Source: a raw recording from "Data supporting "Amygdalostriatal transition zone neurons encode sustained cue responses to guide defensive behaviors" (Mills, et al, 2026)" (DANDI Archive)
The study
The authors record from neurons of the amygdalostriatal transition zone (ASt), between the amygdala and the tail of the striatum, in freely moving mice during a Pavlovian reward/shock tone task or contextual fear conditioning. They ask how ASt neurons represent threat and reward cues and how this relates to defensive behaviour.

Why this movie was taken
It is one of many sessions, from several mice in the fear-conditioned or the unconditioned (control) context. Here a male Drd2-Cre mouse (J895) is in the control context on day 4. A head-mounted one-photon Miniscope images a calcium indicator (not named) in Drd2-expressing ASt neurons; it brightens when a neuron is active. Left: fluorescence, mostly out-of-focus glow. Right: change from each pixel's 30th-percentile baseline in this clip, smoothed (including over 3 frames), diffuse background subtracted; active cells are bright spots, paired light and dark edges are residual motion. The clip lasts 59.57 s (178 frames, about 0.34 s apart, each averaging 5 raw frames), starting 26 s into the recording. No stimuli are logged. The movie was motion-corrected by the authors; bleaching was not corrected. Scale not recorded; behaviour is not shown. The excerpt was not chosen for its content and may be uneventful.

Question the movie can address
Which cells, if any, change in brightness during this minute, when, and for how long?

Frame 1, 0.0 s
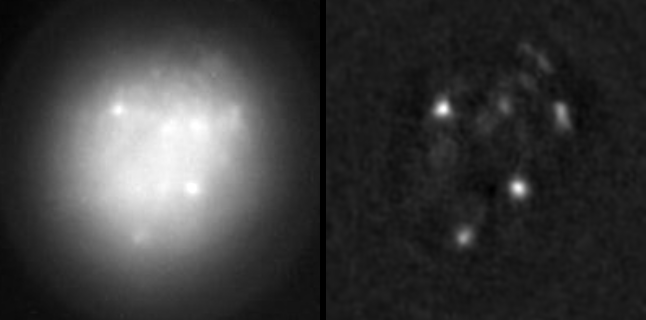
The Drd2-expressing neurons of the ASt are probably mostly GABAergic, indirect-pathway-like projection cells, as elsewhere in striatum. In striatum, such cells rest hyperpolarized and stay nearly silent until convergent excitatory input, here likely from amygdala, cortex and thalamus, drives them to fire. Spikes open voltage-gated calcium channels, calcium binds the indicator, and fluorescence rises quickly, then decays over roughly a second or more as calcium is cleared. Brightness therefore reports bursts of firing rather than single spikes, while dopamine acting on Gi-coupled D2 receptors normally lowers these cells' excitability. With the mouse in the control context and no stimuli logged, this minute samples ongoing activity, against which threat-related firing could be compared.

A sparse subset is already active as the clip opens: three compact somata stand well above their own baselines, and a fourth, elongated source may be two neighbouring cells or one cell blurred by motion. Several dimmer, broader patches are probably weakly active or deeper neurons whose light is scattered. Most of the field stays near baseline, although the raw glow shows abundant out-of-focus fluorescence. These calcium rises began before or at clip onset, so their start and duration cannot yet be judged.

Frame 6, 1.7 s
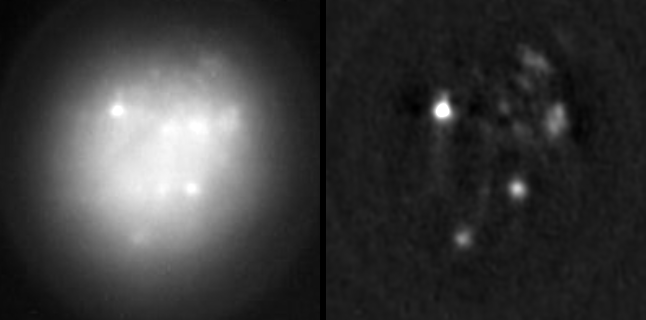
The ASt neurons are changing independently: several sites gain calcium while two somata lose it. The upper-left soma, already active at the start, brightens over the first second until the display saturates, and the raw fluorescence shows the same rise. A burst or a longer spike train would both fit, because smoothing over about a second blurs the onset and saturation hides what follows. The lower-right soma and the one below it dim slightly but stay well above baseline, which fits slow calcium clearance after firing, or weaker firing that continues. Changes in opposite directions argue against a shared shift in illumination or focus.

The elongated source at the right broadens inward because a second focus beside it brightens from about 0.7 s, and the patch near the upper margin starts to brighten at the same time. The tissue shifts slightly and a dark margin forms on the outer side, but the overall shift is only a small fraction of a soma's width, too little to explain rises this large. Recruitment of a second right-hand neuron and an upper-margin source is therefore probable, although their blurred shapes suggest they lie out of focus.

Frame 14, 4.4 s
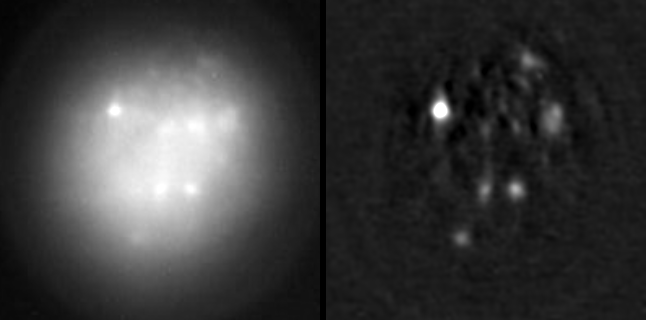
Another Drd2 neuron joins the active set: a soma beside the lower-right cell, near baseline at 1.7 s, becomes distinct by 2.7 s, peaks near 3.7 s and then levels off. It also strengthens in the raw fluorescence, and its rise begins before the motion pattern appears, so motion alone is an unlikely cause. A climb lasting about 2 s fits a burst or short train of spikes under excitatory input, with smoothing stretching the onset. Its close neighbour meanwhile dims slightly, so adjacent cells are not simply following a shared drive.

The patch near the upper margin also keeps brightening, to a peak near 3.4 s, while the second right-hand focus peaks by about 2 s and starts to fall, so these two sources follow separate time courses. The upper-left neuron stays high throughout, although its display is saturated and small changes are hidden there. The lowest soma keeps fading slowly, as expected if calcium is being cleared.

From about 3.4 s, paired light and dark edges spread across the upper field as the tissue shifts slightly, so the fine flecks there, and the faint streak above the new cell, cannot be taken as activity.

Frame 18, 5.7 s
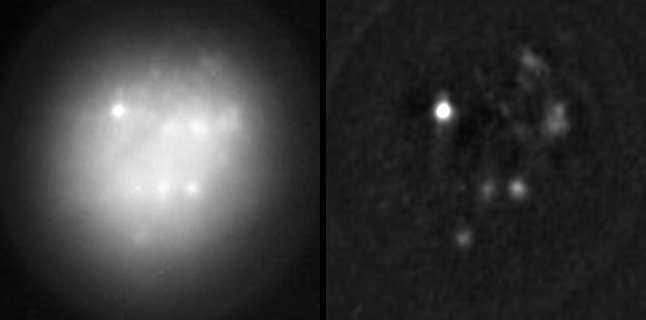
The Drd2 neuron that joined last has passed its peak but keeps most of its calcium signal: by 5.7 s it retains about two thirds of its peak, while its close neighbour loses signal slowly. Its spot in the raw fluorescence stays nearly as bright after the motion edges have faded, which argues that the rise was real neuronal activity rather than displaced tissue. Firing has probably slowed, with pumps and buffers clearing the ion gradually, so the transient is already lasting more than a couple of seconds.

The upper-left soma stays saturated for a further 1.3 s, and the lowest soma remains elevated but fading. The right-hand source and the upper-margin patch persist after most motion edges have gone, so both probably include real neuronal activity, though the uneven shape of the right-hand source does not cleanly resolve one cell from two. The flecks between the upper cells largely vanish, supporting their reading as motion.

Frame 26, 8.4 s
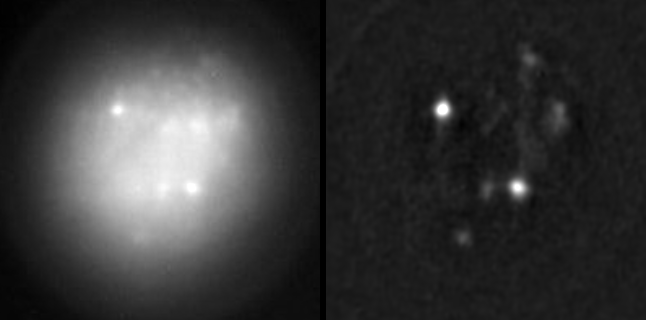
The lower-right Drd2 neuron starts a second calcium rise before its earlier signal has returned to baseline. After declining and then holding steady, it brightens from about 6.1 s and is close to its highest at 8.4 s, with its spot also strengthening in the raw fluorescence. A climb over more than 2 s fits renewed, repeated spiking, probably because excitatory input has increased. Its neighbour, still above baseline, keeps fading and does not follow, so a shared movement or illumination change explains this rise poorly.

The upper-left neuron may be past its peak: its saturated core shrinks slightly, suggesting that firing has eased and clearance now exceeds entry, though it remains strongly elevated. The lowest soma, the right-hand source and the upper-margin patch fade slowly, so the active set is shifting rather than rising together.

A broad, faint haze appears above and outward of the brightening soma from about 6.7 s. It could be scattered light from deeper cells or neuropil, but residual motion or uneven background subtraction is equally possible.

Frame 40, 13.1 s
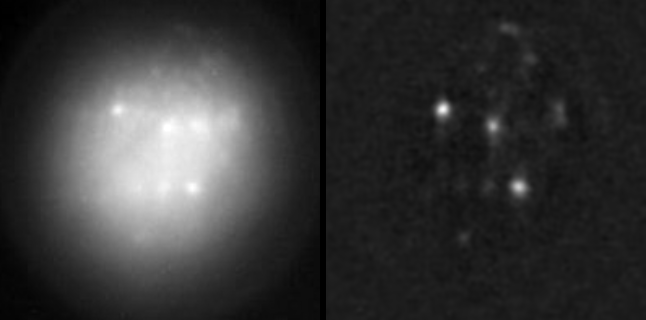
A previously quiet Drd2 neuron is recruited between the upper-left cell and the right-hand source while the two strongest cells wind down. Its soma emerges from about 10.4 s, strengthens until about 12.8 s and then levels off or dims slightly. Its spot in the raw fluorescence also strengthens, and it keeps growing as the surrounding motion flecks fade, so a real calcium rise is likely. The roughly 2 s climb fits a burst or train of spikes, probably driven by input the other active cells do not share.

The lower-right neuron peaks near 8.8 s, then loses about a third of its signal by 13.1 s. The lowest soma and the lower-right cell's neighbour have fallen at a similarly slow pace, so slow calcium clearance or a slow indicator could set this rate; continued spiking is possible but not required. The upper-left neuron also declines but has remained elevated for all 13 s, and the lowest soma is well down towards baseline.

The haze largely disappears while the soma below it is still bright, favouring motion or background subtraction over scattered light from that cell. A faint arc near the upper margin from 12.5 s lacks a soma-like shape and may be motion.

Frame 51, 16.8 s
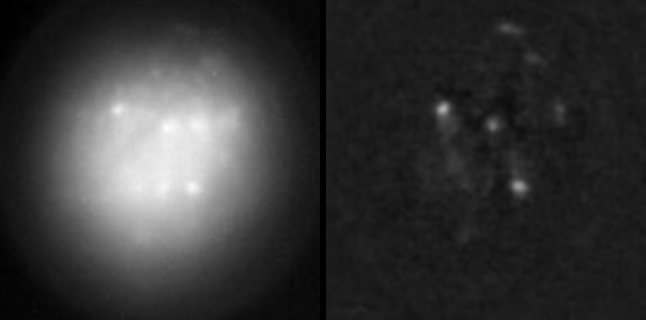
The active Drd2 neurons now wind down together, and no new soma clearly joins them. The upper-left cell loses signal steadily over nearly 4 s but is still well above baseline, as is the lower-right cell, whose decline has now lasted almost 8 s. The central neuron also dims, with a small rebound near 16 s, and still keeps more than half of its peak at 16.8 s. The lowest soma has almost returned to baseline. Because several cells decline at similar slow rates, calcium clearance or a slow indicator may set the pace as much as tapering firing.

From 13.8 s, a diffuse tail grows below the upper-left soma and spreads downward while the soma itself fades. It could be neuropil or deeper cells, but dark margins form above that soma and beside the central one, so tissue displacement is the likelier cause. A second diffuse glow builds just above the lower-right soma while that soma dims, so it is not simply that cell's scattered light; deeper cells or neuropil may be becoming active. A small shift in focus could also contribute to the shared dimming, so these falls are weaker evidence of independent activity than the earlier opposing changes.

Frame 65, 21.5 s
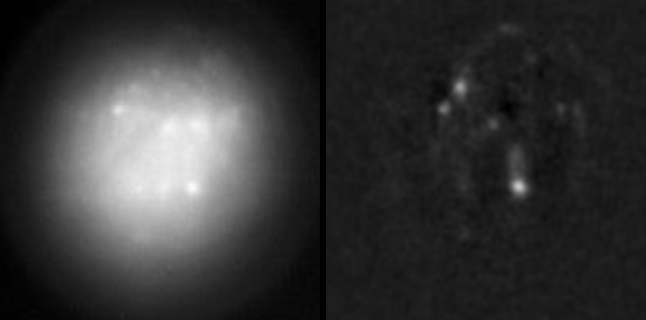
The lower-right Drd2 neuron begins a third calcium rise and a new neuron is recruited beside the upper-left cell, ending the shared wind-down. The lower-right soma stays near level until about 18.5 s, then climbs to a peak near 20.2 s, probably because a fresh run of spikes admits calcium faster than it is cleared. The new soma is just detectable at 19.5 s and near its maximum by 20.9 s, with a matching rise in the raw fluorescence, which fits a burst. A faint arc reaching toward it and nearby dark margins mean motion may contribute, but the size of the rise makes motion alone unlikely.

The upper-left and central neurons keep fading over the same seconds, so a common focus shift cannot explain all these changes.

The glow above the lower-right soma keeps growing, already rising before that cell does, and peaks with it near 20.5 s. It lies nearer the soma than the haze seen around 7–8 s, about one cell width away, so it is not a recurrence in the same place. Its early, gradual growth favours deeper cells or neuropil over scatter from this soma alone.

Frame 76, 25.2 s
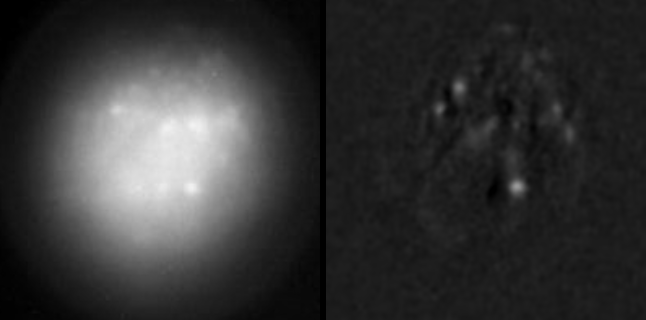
The Drd2 neurons return to winding down, and no new soma is convincingly recruited. The lower-right cell's third calcium rise has passed its peak: it dims gradually over nearly 4 s but remains well above baseline while pumps and buffers clear calcium. The upper-left cell also fades slowly. Its recently recruited neighbour loses signal steadily, keeping about two thirds of its peak at 25.2 s, and the central neuron stays weakly elevated. The new cell's rise took less than 2 s but its fall is several times slower, as expected of a short burst reported by slowly cleared calcium or a slow indicator, so a long signal here need not mean long firing.

A diffuse patch forms beside the central soma from about 22.2 s and persists, so out-of-focus cells or neuropil may be active there. The glow above the lower-right soma fades alongside that cell, which fits related deeper activity or scattered light without proving either.

At 25.2 s, tissue displacement puts dark margins beside several somata at once. The central patch's elongation and the new right-hand spots are therefore not secure evidence of firing.

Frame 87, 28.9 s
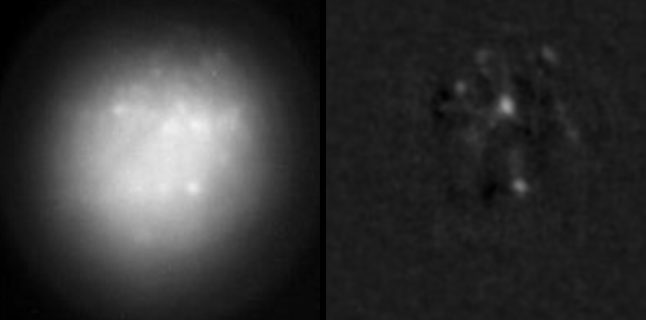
A Drd2 neuron near the centre of the upper field, weakly lit as the clip opened but quiet since, is recruited while the lower-right cell continues its decline. The soma is barely visible at 26.9 s, distinct by 27.6 s and at about its maximum by 28.9 s. This 2 s climb fits a burst or train of spikes, probably driven by input that the fading cells do not share. Its site looked dark at 25.2 s, so returning tissue may have contributed to the early rise, and faint lines around it show renewed motion. However, its compact, steady growth and a matching rise in the raw fluorescence favour calcium entry.

Of the upper-left pair, the outer soma fades to baseline beside a dark margin and its partner dims to a weak level. The right-hand spots shrink to a thin streak, so they still give no secure evidence of firing. Two faint patches near the upper edge persist for one to three seconds, and could be weakly active cells or displaced tissue. The glow above the lower-right soma lingers as that cell dims, which weakens simple scatter from it as the source.

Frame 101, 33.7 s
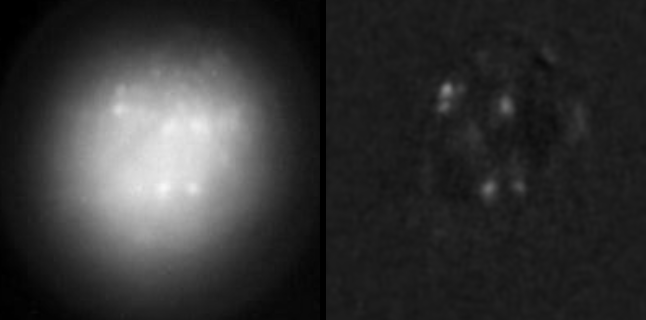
The active set turns over again: Drd2 neurons in two places gain calcium while those active at 28.9 s lose it. In the upper-left cluster, one soma emerges from about 29.6 s and peaks near 32.0 s. At 30.6 s it sits side by side with the fading neighbour recruited near 20 s, so the two are separate cells. A second source just below it becomes distinct by 33.0 s, at nearly the same place as the original upper-left soma, which is therefore probably rising weakly again rather than being a new cell. The dark margin there vanishes as they appear, so returning tissue probably contributed, especially to the weaker lower source.

The neighbour of the lower-right cell rises from about 31.3 s and is still climbing at 33.7 s, with a matching spot strengthening in the raw fluorescence. Its site was below baseline until then, either from displacement or unusually low activity. It occupies the same position as the cell seen at 4.4 s, so this neuron has fired in two separate episodes.

The upper-central neuron dims slowly after about 29 s and the lower-right cell becomes faint, consistent with slow calcium clearance. The upper-right spot gains a paired dark edge, so motion explains it better than weak activity.

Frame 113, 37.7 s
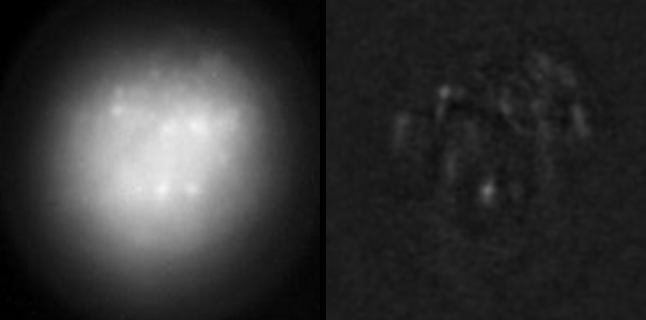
One Drd2 neuron, the neighbour of the lower-right cell, is the strongest remaining calcium signal as the rest of the active set winds down. It peaks around 34.3–35.0 s, then loses roughly a fifth by 37.7 s. This fall is as slow as those of other cells in the clip, so slow clearance or a slow indicator may explain it without continued spiking. The lower-right cell fades to near baseline by 37.4 s at the rate it was already falling, and the upper-central neuron becomes faint over almost 9 s from its peak.

In the upper-left cluster, the upper soma dims to about half its peak, while the lower source, at the original soma's place, stretches into a thin streak beside a dark margin. Its weak second rise is therefore less secure.

A right-hand source strengthens by about 35 s, then narrows. It lies more than a cell width outside the source seen at the start, so it is not that neuron resuming activity. Because elongated patches also appear on the opposite side from 36.3 s, and arcs spread across the upper field at 37.7 s, tissue displacement probably explains much of this, and no new neuron is convincingly recruited.

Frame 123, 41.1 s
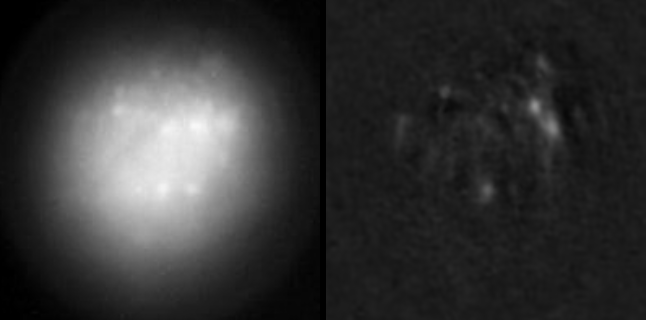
At least one more Drd2 neuron is recruited, in the upper right, as the neighbour of the lower-right cell winds down. The new soma is visible by 38.4 s, distinct by 39.4 s and still brightening at 41.1 s. A climb of more than 3 s, slower than the roughly 2 s rises of other cells here, fits sustained or repeated spiking, probably driven by input the fading cells do not share. Its rise is well under way before a dark margin forms nearby, and the raw fluorescence follows it, so motion alone explains it poorly.

An elongated source just below it strengthens quickly from 40.0 to 41.1 s. It lies where the second right-hand focus brightened in the first two seconds, and it also strengthens in the raw fluorescence, which favours a neuron starting to fire again. The patch on its outer side gives way to a dark margin over the same second, however, so tissue displacement probably contributes.

The lower-right cell's neighbour dims until about 39.4 s, then holds, still elevated about 6 s after its peak. The upper-left soma also fades. A patch near the upper margin strengthens until about 40 s and then weakens, remaining ambiguous between weak activity and motion.

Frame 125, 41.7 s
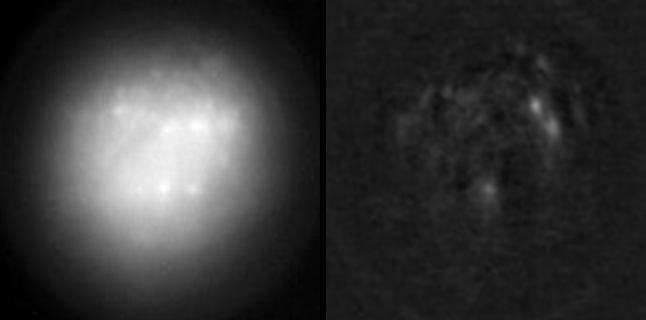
No further Drd2 neuron is convincingly recruited in this 0.6 s, and the two active sites in the field hold their calcium rather than shutting off. The upper-right soma stays compact and close to its earlier level, as expected if spiking continues or a slow indicator is still clearing; the interval is too short to tell which.

The elongated source below it dims slightly and becomes more distinct from that soma as the dark margin on its outer side weakens. This supports the idea that displacement inflated its quick rise, but its persistence makes a second active neuron more likely than motion alone.

The lower-right cell's neighbour stops fading, and its soma becomes slightly rounder with a faint tail below. Renewed firing is possible, but the tail appears as flecks and arcs spread across the upper field, so tissue movement may account for the change. The upper-left soma is now hard to separate from those flecks.

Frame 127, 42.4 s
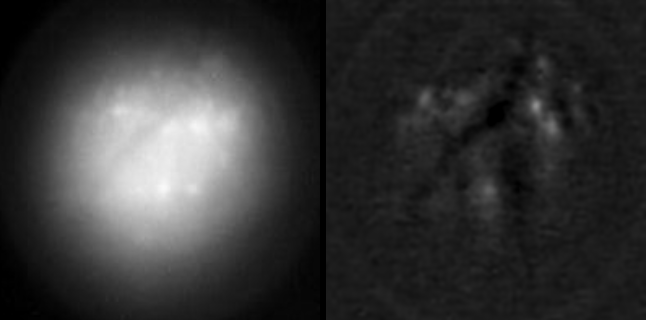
A blood vessel crossing the field probably causes the widest change here, rather than a change in Drd2 neuron firing. A dark, branching band, faint at 42.1 s, deepens by 42.4 s along a diagonal dark line that is present in the raw fluorescence throughout and now sharpens. Haemoglobin absorbs both excitation and emission light, so a vessel shades the cells and glow beneath it. The band lacks a clear matching bright edge and is far deeper than the small sideways shift would produce, so a focus shift that sharpens the vessel fits better. The vessel could also be dilating, but such a rapid change across much of the field favours displacement.

The upper-right soma and the elongated source below it dim only slightly, so their calcium probably remains elevated. The lower-right cell's neighbour broadens without losing signal, which suggests defocus, while the lower-right cell drops below its baseline as a dark band reaches it, so that fall cannot be read as neural. Outside the original upper-left soma, a compact, soma-sized spot appears within the last second, more than a cell width from it. It may be a neuron starting to fire, but its onset coincides with the shift, so recruitment is not yet proven; a broader patch beside it is even less secure.

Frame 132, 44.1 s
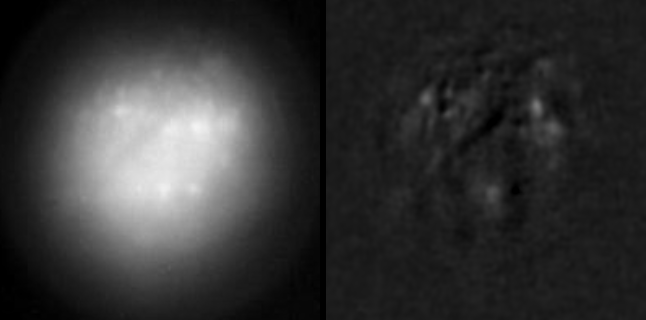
The vessel's shadow recedes while several Drd2 neurons keep their calcium elevated. The shadow is deepest around 42.7 s, loses its branches by 43.4 s and remains as a thin diagonal line at 44.1 s. Shrinkage within about a second favours refocusing, although a brief change in vessel calibre is not excluded. The tissue has not fully returned: a slight sideways displacement persists and even grows a little.

The compact spot outside the original upper-left soma peaks near 43 s and remains bright as the shadow fades, with a matching spot in the raw fluorescence. Its persistence and size make a newly active neuron more likely than a motion edge, although the streaks beside it do fit motion and may exaggerate it. The upper-right soma stays compact with only slight loss, while the source below it dims and spreads, which could be declining activity, defocus or both. The lower-right cell's neighbour remains weakly elevated.

The lower-right soma stays below its baseline after the broad shadow over it lifts. Its earlier activity may have raised that baseline, so a quiet cell could look dark, but its spot persists in the raw fluorescence and motion may contribute.

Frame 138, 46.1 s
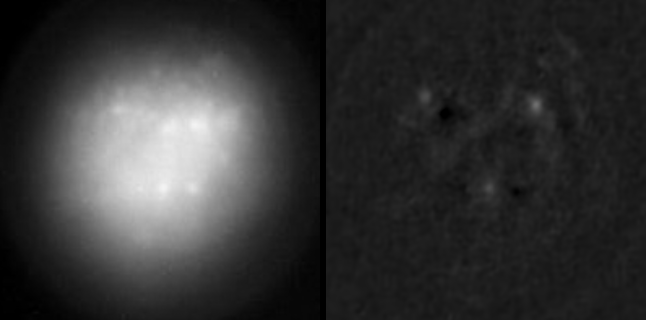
The tissue has largely settled back into place, leaving a small set of Drd2 neurons with genuine differences in calcium. The vessel's shadow thins from 44.8 s and is gone by about 45.8 s, together with most of the flecks, which favours displacement or refocusing over a lasting change in vessel calibre.

The upper-right soma remains compact and bright about 5 s after its peak, through continued spiking, slow clearance or both. The outer upper-left neuron that appeared near 42 s is still elevated although the motion has gone, which strengthens the case that it fired. The lower-right cell's neighbour stays weakly elevated. The source below the upper-right soma fades by 45.4 s as the motion subsides, so its brightness was partly displacement.

Two compact, soma-sized spots stay below baseline after the flecks clear: the lower-right cell, which is slightly less dark at 46.1 s, and the original upper-left soma, whose place the second spot occupies. These are the two cells that dominated the early activity, so each was judged against a baseline raised by its own long signal and now looks dark because it is quiet. Bleaching or slight residual displacement could contribute; active inhibition cannot be inferred.

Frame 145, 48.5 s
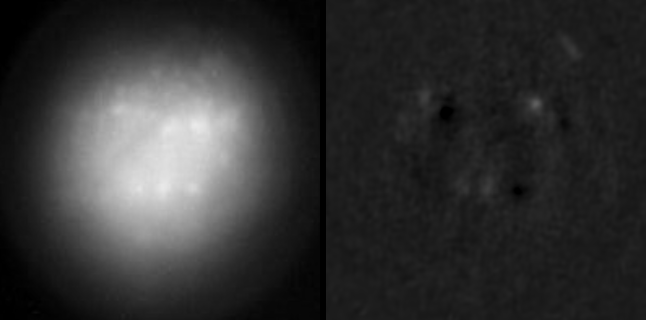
The Drd2 population is mostly quieting, with little sign of strong new firing. The upper-right soma dims slightly over 2.4 s but stays compact and the strongest source, about 7 s after its peak. It still holds roughly half of that peak, a decline about as slow as most others in this clip, so slow clearance could account for it without continued spiking. The outer upper-left neuron and the lower-right cell's neighbour also fade.

From about 46.8 s a faint second spot appears beside that neighbour, on the side away from the lower-right cell, with a matching spot in the raw fluorescence. It peaks near 47.5 s and then weakens a little. Weak signals also appeared here near 10 and 17 s, which makes a weakly active neuron more likely than displacement.

The lower-right cell darkens again, so its slight recovery at 46.1 s was not sustained. This fits a quiet cell whose baseline was raised by its long earlier activity. The original upper-left soma likewise stays dark. The streak near the upper margin is too elongated for a soma and may be a displaced tissue edge.

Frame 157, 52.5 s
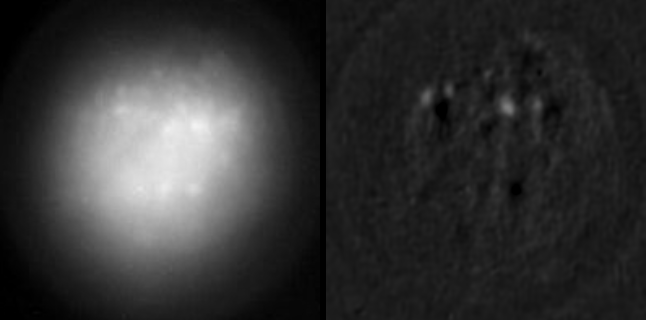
A Drd2 neuron just inward of the upper-right soma fires again, ending the quiet spell. It occupies the same place as the upper-central cell that was bright near 29 s, so this is a second episode rather than a new recruit. It begins to rise near 50.8 s, before the strongest motion, is distinct by 51.8 s and is the brightest source at 52.5 s. A compact soma gaining signal over about 1.5 s fits a burst or short train of spikes. Dark patches and arcs spread as it grows, however, so displacement may exaggerate the rise.

The upper-right soma slowly dims and narrows, still above baseline about 11 s after its peak, consistent with slow clearance. The lower-right cell's neighbour and the faint spot beside it fade to near baseline by about 52 s.

The outer upper-left neuron fades until 51.2 s, then brightens abruptly in step with the motion, so renewed firing there is unproven. A second spot appears beside it by 52.5 s, at the place of the upper-left cell that peaked near 32 s; it too may be firing again, but it is still weak. The original upper-left and lower-right cells stay dark throughout, which supports a sustained quiet state after their earlier activity.

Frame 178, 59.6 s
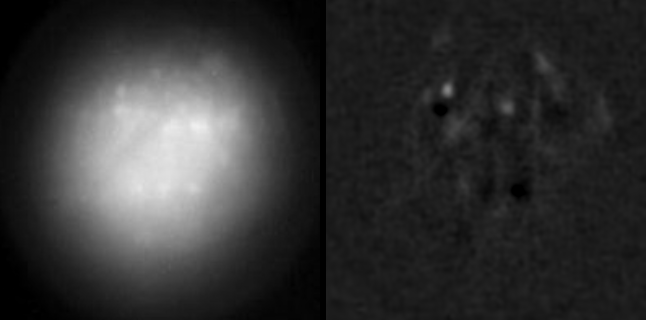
Two Drd2 neurons carry most of the remaining calcium signal as the clip ends, and both are winding down. The upper-central soma peaks around 53.8 s, then loses about half its signal by 59.6 s. The upper-left soma that also fired near 32 s rises to a peak between about 54 and 56 s and loses about a quarter. Both stay compact after the flecks subside, and both strengthen in the raw fluorescence, which strengthens the case for real firing at 52.5 s, probably bursts or spike trains followed by slow clearance. The outer upper-left soma and the upper-right soma fade to a weak level.

A faint, soma-sized patch rises from about 53.8 s to a peak near 54.9 s beside the lower-right cell's neighbour, where a weak spot appeared at 48.5 s, and still holds about half its signal at the end. Its return, with a matching change in the raw fluorescence, makes a weakly active neuron there more plausible. The neighbour itself becomes slightly dark, and the lower-right cell and the original upper-left soma stay dark, as expected of quiet cells with baselines raised by earlier activity, though bleaching may contribute. The late upper-right streak and the diffuse patch below the upper-left pair more likely reflect displacement or out-of-focus light.

